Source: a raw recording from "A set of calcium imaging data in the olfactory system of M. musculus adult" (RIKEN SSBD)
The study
In vivo two-photon GCaMP imaging of the adult mouse olfactory system, from sensory neurons to mitral/tufted cells, comparing activity during nasal airflow and during odors at several dilutions.

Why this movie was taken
It is one trial of a concentration series with guaiacol, acetophenone and blank trials. The mouse is alive and tracheotomized, with artificial sniffing at one cycle per 0.6 s (inferred). GCaMP3 reports calcium in mitral/tufted cells of the olfactory bulb (dendrites in glomeruli, inferred). Odor and dilution, guaiacol 1:300, are inferred from the file label. Both panels show the same 497 x 24 µm strip. Top: fluorescence in gray, lightly smoothed. Bottom: dF/F against the mean of 48-53 s, with 4 µm blur: black no change, red +30%, yellow +80%, white +150% or more, blue -25%, cyan -50%. 208 frames, 0.106 s apart, each the mean of 3 scans, cover 48.0 to 69.8 s of a 73 s recording. Stimulus times are not recorded; odor onset at about 55 s is inferred from sampled trials of the series, and offset is unknown. Motion, bleaching and detector offset are uncorrected, so focus shifts or drift can mimic signal changes.

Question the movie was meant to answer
Does calcium in this strip change around the time of the odor, and if so where, when, in which direction and for how long?

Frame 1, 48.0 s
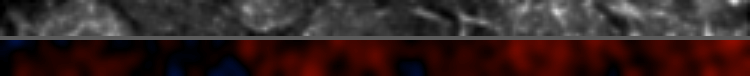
Mitral and tufted cells of the olfactory bulb send their apical dendrites into glomeruli, where axons of sensory neurons that share one odorant receptor release glutamate onto them. Periglomerular and short-axon cells inhibit the same tufts, so an odor can either raise or lower their calcium. Many sensory neurons also respond to the pressure of airflow [PMC8007577], so each artificial sniff can drive the bulb even without odor. GCaMP3 reports the calcium that enters during depolarization and spiking. It lost its signal with a decay time of about 0.2 s in beating heart cells [PMC4630588], fast enough to follow successive 0.6 s sniffs in smoothed form. The trial asks how guaiacol, probably arriving near 55 s, changes this airflow-driven baseline.

The strip cuts through several rounded, finely textured neuropil patches, some about 60 µm across, which are probably glomerular dendritic tufts. Darker gaps separate them, and thin bright processes cross between some of them, probably dendrites.

The tissue is in its pre-odor state. Calcium signal sits slightly above the 48-53 s mean across much of the strip, by about 4-9% in most tufts and no more than about 20% anywhere, while the dim neuropil beside the large bright tuft is at baseline. Such a broad, shallow elevation could be one phase of a sniff-driven cycle or ongoing activity, but a single frame cannot separate these from bleaching or a focus shift.

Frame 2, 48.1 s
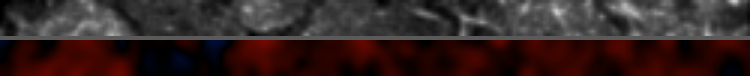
The mitral and tufted cell tufts remain in their pre-odor state, with calcium still about 4-8% above the 48-53 s mean across most of the strip. The large bright glomerular tuft rises from about 4% to 8%, while neuropil at the opposite end is already falling, from about 11% to 4% at the extreme end of the strip.

The two ends therefore appear to be at different phases of a small calcium change. Each difference is larger than the 1-2% frame-to-frame scatter of these regions, so photon noise alone is a poor explanation. GCaMP3's decay, about 0.2 s in heart cells, can also accommodate a fall of a few percent in one frame. Glomeruli whose sensory neurons fire at different moments of the airflow cycle would probably produce such an offset, although a slight tissue shift could too. Airflow drive would have to show up as a rise recurring about every 0.6 s.

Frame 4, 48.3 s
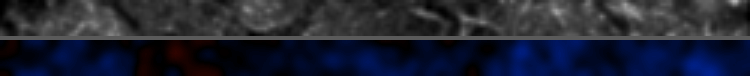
Calcium signal in the mitral and tufted cell tufts swings from shallowly above the 48-53 s mean to shallowly below it across nearly the whole strip within about 0.2 s. Average levels go from 4-8% above to 2-7% below, passing through a patchy near-baseline state. The far-end neuropil crosses first and, with the neuropil next to it, is now lowest, while the large bright tuft is still on its way down. The dim neuropil beside the large tuft barely moves, ending about 1% above baseline.

A shared fall fits the trough after a sniff-driven calcium rise, since airflow reaches many glomeruli together, and the size of the drop is within what GCaMP3's decay allows. A slight axial tissue movement, perhaps from heartbeat or breathing, could also dim bright tufts together while their outlines stay in place. Odor-evoked inhibition is unlikely this long before the inferred onset.

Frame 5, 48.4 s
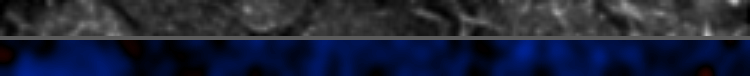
Mitral and tufted cell tufts settle into a shared low phase, with calcium signal about 4-8% below the 48-53 s mean along almost the whole strip. The large bright tuft dims more uniformly and reaches its low about 0.1 s after the far-end neuropil, which has already begun to recover. The neighbouring dim neuropil, which had hardly changed, is now about 2% low.

High to low in about 0.3 s is half of the inferred 0.6 s sniff cycle, so falling airflow drive from sensory neurons is a reasonable candidate. The baseline mean itself probably includes airflow-driven calcium, so signal can decay below it between sniffs. Tissue motion is still possible, although the main dendrites hold their positions. A sniff origin predicts recovery by roughly 48.6-48.7 s and repeated cycles thereafter.

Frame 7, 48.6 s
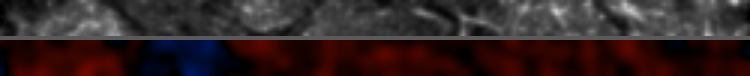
Mitral and tufted cell tufts climb out of the shared low phase, and calcium signal along most of the strip now sits about 4-7% above the 48-53 s mean. Neuropil toward the far end crosses baseline first, and the large bright tuft follows about 0.1 s later. This recovery came when the sniff hypothesis predicted, completing roughly one 0.6 s cycle, so airflow-driven glutamate release from sensory neurons gains support.

The dim neuropil beside the large tuft remains about 4% low while the others rise. Its cells may be inhibited through periglomerular or short-axon cells, or driven at a later phase of the sniff, but its swing is only a few percent, close to the noise. Axial tissue movement could also produce different timings, and breathing through the tracheotomy may have a similar rhythm. One cycle cannot separate these, and none of it is an odor response.

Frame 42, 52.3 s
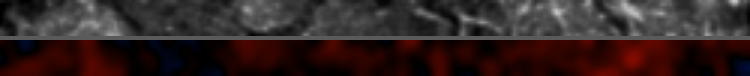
The mitral and tufted cell tufts are still in their pre-odor rhythm, with no lasting change about six cycles later. Their calcium signal again swings from above to below the 48-53 s mean and back in 0.60 s, by only about 5-8% either way, and the tufts and dendrites keep their outlines. The rhythm matches the artificial sniff period and has nearly the same phase in other trials of this series, including a blank. That fits a source tied to the sniff pump rather than heartbeat or free breathing. Lateral shifts at this rhythm are below about 0.05 µm, so sniff-locked drive from airflow-sensitive sensory neurons is the best explanation. Anesthetized and awake mouse bulbs show the same kind of locking without odor [PMC7378796].

The order repeats too: on average the far-end neuropil leads the large bright tuft by about 0.07 s. The dim neuropil beside that tuft swings only about 2%, roughly 0.06 s after the large tuft and 0.12 s after the far end. In this cycle it stays high for 0.1-0.2 s after the others have fallen, then settles to baseline as they recover. Later sensory input or local inhibition could probably set that lag. Small axial motion driven by the pump is not excluded, and mixing with neighbouring signal could also shape so weak a rhythm.

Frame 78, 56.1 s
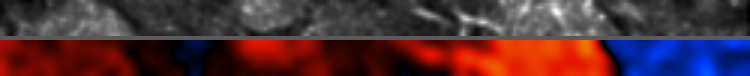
The mitral and tufted cell tufts have left their shared airflow rhythm for a glomerulus-specific state, probably the response to guaiacol. The tuft next to the crossing dendrites responds first. On the sniff beginning near 55.1 s its calcium reaches about 20% above baseline, roughly twice its usual sniff peak, and falls back to 5%. On the next sniff it climbs from there at 55.5 s to about 70% by 55.8 s, then drops to about 40%. The large bright tuft shows no clear extra response to the first sniff, dipping to 10% below baseline at 55.5 s, and then joins the rounded middle tuft in peaks of about 30-35% at 55.8-55.9 s. The dim neuropil beside the large tuft stays near baseline.

The adjoining far-end neuropil fails to rise on the first sniff and sinks instead, from about 7% below baseline at 55.3 s to 15% by 55.5 s, with residual sniff modulation. Its suppression therefore starts on the same sniff as its neighbour's excitation. Periglomerular or short-axon inhibition could explain this, since short-axon cells link different glomeruli [PMC6565375]. Stable outlines and opposite signs across a sharp border argue against a focus shift. In a blank trial of the series the same neuropil rises by up to 17% after 55 s while the large tuft falls, so the stimulus switch itself alters the bulb's activity but cannot supply this pattern of signs. What I treated as one far-end region evidently holds at least two functional units.

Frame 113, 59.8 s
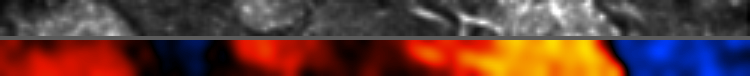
The mitral and tufted cells hold the probable guaiacol response for about four seconds, with each sniff still riding on it. In the strongly excited tuft, calcium builds over three sniffs to a peak of about 93% above baseline at 57.0 s. Its sniff peaks then decline slowly to about 77% at 59.3 s, with troughs sinking from about 55% to 38%. The large and middle tufts follow the same course, from about 45% and 53% at their best to 36% and 40%, so drive is adapting gently in all three. The crossing dendrites share this raised level and probably belong to the strong tuft's glomerulus.

The neuropil between them and the middle tuft behaves differently: it peaks about 0.1 s later at roughly 27% and is back near baseline by 59.7 s. GCaMP3's slowness alone therefore probably does not explain the strong tuft's raised trough, and continuing sensory input or persistent depolarization is likely.

A small spot at the strong tuft's far border behaves differently again, building from about 10% to more than 50% over these four seconds, perhaps a process or cell with slower calcium. The far-end neuropil stays about 11-18% below baseline with its sniff swing cut to about a third. Sustained local inhibition fits this. The dim neuropil beside the large tuft stays within a few percent of baseline.

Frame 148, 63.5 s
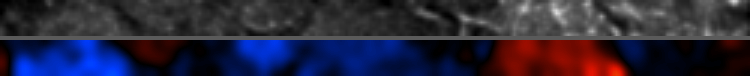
The mitral and tufted cells have left the sustained guaiacol state abruptly, between the sniff at 61.2 s and the next. The large bright and middle tufts fall from about 30% above baseline to 15-18% below within about a second and then stay 12-20% low with little sniff modulation. The odor stream probably ended near 61.5 s. A blank trial of the series also shifts back to its pre-stimulus rhythm at about that time. It shows no undershoot of these tufts, and a more dilute guaiacol trial shows none either, so bleaching is an unlikely cause. Adapted sensory neurons, lingering inhibition or afterhyperpolarization could each blunt airflow drive. In another study, glomerular habituation after a much longer odor was traced mainly to the sensory neurons [PMC4585128].

The strongly excited tuft declines more slowly, its sniff peaks stepping down through about 40, 30, 22 and 15% while its troughs reach baseline by 63.3 s. That is too slow for GCaMP3 alone and suggests lingering odor or slowly fading firing. The spot at its far border fades less, to about 25-35%.

The far-end neuropil does the reverse. It jumps from 17% below baseline to baseline between 61.5 and 61.8 s and cycles again at nearly its pre-odor size, as expected if inhibition there has lifted. The dim neuropil beside the large tuft rises slightly, to about 8%, near 63 s and returns to baseline.

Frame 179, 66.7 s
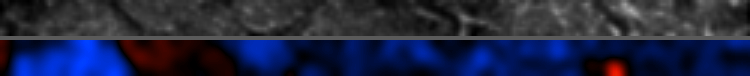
The strongly excited tuft has lost its remaining guaiacol excitation. Its sniff peaks step down from about 15% to baseline by 65.4 s, and calcium now cycles between about 10% below the 48-53 s mean and near baseline. That tail outlasted GCaMP3's decay, so clearing odor or fading mitral/tufted firing is more likely than slow dye kinetics.

The far-end neuropil keeps the airflow rhythm it had already regained, swinging from about 11% below baseline at 66.3 s to about baseline by 66.5 s, in step with its once-excited neighbour. Its inhibition has evidently lifted.

Recovery is uneven. The large bright tuft remains 15-21% low and the middle tuft 11-17% low, both with less than half of their earlier sniff swing, while the dim neuropil between them stays a few percent high. Lasting adaptation or inhibition is the likelier hold on the two tufts. A blank trial keeps them within about 2% of baseline over the same seconds and shows full sniff swings, so bleaching or ordinary drift does not account for the deficit. An axial shift peculiar to this trial is not excluded.

The border spot is still about 25-30% high at its core but is fading slowly. It appears at the same place with stronger guaiacol and not in a blank trial, and lateral tissue shift is about 0.1 µm or less, so slow calcium in a process or cell at the glomerular border is more likely than displacement.

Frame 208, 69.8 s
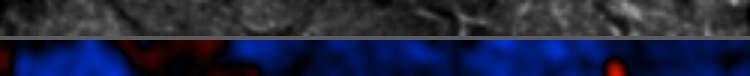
The mitral and tufted cells are returning to airflow-paced activity, but from a lower calcium level than before the odor. The large bright tuft, weakly modulated at 66.7 s, now swings from about 16% below the 48-53 s mean at 69.4 s to about 7% below at 69.7 s, roughly half its pre-odor swing. The middle tuft recovers alongside it, from about 16% to 8% below. The far-end neuropil leads them and briefly passes slightly above baseline. The dim neuropil beside the large tuft fluctuates only between 0 and 10% high, too weakly to fix its phase in one cycle. This fits renewed sniff-locked sensory drive, with the usual caveat of sniff-locked axial motion.

The once strongly excited tuft remains mostly 4-12% low. Adaptation or lingering inhibition could hold all three tufts down. Over the same seconds a blank trial shows offsets of 3% or less in these tufts, so general bleaching explains only a small part, while an axial shift in this trial could still contribute.

The border spot has faded further, to roughly 20% on average with a small sniff ripple, less than half its peak. A slow decay with a preserved rhythm favours a lingering calcium signal over a displaced structure.

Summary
Odorant receptor neurons release glutamate onto mitral/tufted tufts in glomeruli, and local interneurons can inhibit the same tufts. GCaMP3 reports the resulting calcium. From 48.0 to about 55 s, most tufts cycled together by about 5-8% either side of baseline every 0.60 s. The period, and a phase shared across trials, tie this to the sniff pump rather than heartbeat or free breathing, and lateral motion at this rhythm is negligible, so airflow-driven input fits best. The strongly excited tuft rose to about 20% on the sniff near 55.2 s, then to 70% at 55.8 s and 93% at 57.0 s, and its sniff peaks declined slowly to about 63% at 61.2 s. The large bright and middle tufts were excited more weakly, to about 45-53%, while the far-end neuropil fell about 10-18%, probably through inhibition. Near 61.5 s the pattern reversed abruptly: the far end regained baseline and its rhythm within 0.3 s, and the two weaker tufts undershot by 12-20%. The strong tuft stepped down to baseline by about 65.4 s and then lay slightly below it. Airflow cycling in the undershooting tufts had recovered to about half size by 69.8 s, at a lower level.

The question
Largely answered. Calcium clearly changes near the inferred odor onset, in a glomerulus-specific way. The strongly excited tuft rises on the sniff beginning near 55.1 s, stays high for about 6 s and decays over a further 2-4 s. The far-end neuropil sinks from that same first sniff, stays low until 61.5 s and is back at baseline by 61.8 s. Two other tufts rise, then remain below baseline from about 61.7 s to the end. A blank trial of the series shows none of the large excitation, the far-end fall or the undershoot. It does show a change between about 55 and 61.5 s, with the large and middle tufts about 13% low and the far end up to 17% high at sniff peaks, so switching the air stream, or traces in it, affects the bulb too. The comparison supports guaiacol as the cause. Without recorded stimulus times or repeats of this dilution, the exact latency and offset remain inferred.

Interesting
1. Tufts excited during the odor undershoot by 12-20% from about 62 s and lose more than half of their sniff swing. The undershoot is absent in the blank and 1:2700 guaiacol trials and slightly deeper at 1:100, which argues against bleaching. Receptor adaptation, lingering inhibition or afterhyperpolarization could blunt airflow drive. Confidence is moderate that it is biological, low in the mechanism. Test with repeated trials, a calcium-insensitive reference dye, and imaging of sensory axons beside mitral/tufted dendrites.

2. The far-end neuropil is suppressed directly beside the strongest tuft from the first odor sniff, keeps about a third of its sniff modulation, and recovers at once near 61.6 s, while its neighbour is still about 40% high. The single trials at other guaiacol dilutions show deeper suppression at higher concentration. Lateral inhibition between glomeruli could remove airflow-driven calcium, but the prompt release suggests the inhibition does not simply follow that one neighbour. I am fairly confident in the suppression, less in the mechanism. Test with local GABA receptor blockers or by silencing short-axon cells, across odor dilutions.

3. Glomeruli keep different sniff phases: the far end leads the large tuft by about 0.07 s before odor, in this and four other trials. The dim neuropil, which swings only about 2%, follows the large tuft by a further 0.06-0.08 s. Differently timed sensory input or local inhibition could set a glomerulus-specific sniff phase. Confidence is fair for the order, low for the cause, because the indicator is slow and axial motion could mimic it. Test with a faster indicator, recorded airflow and axial motion correction, and by stopping airflow while breathing continues.

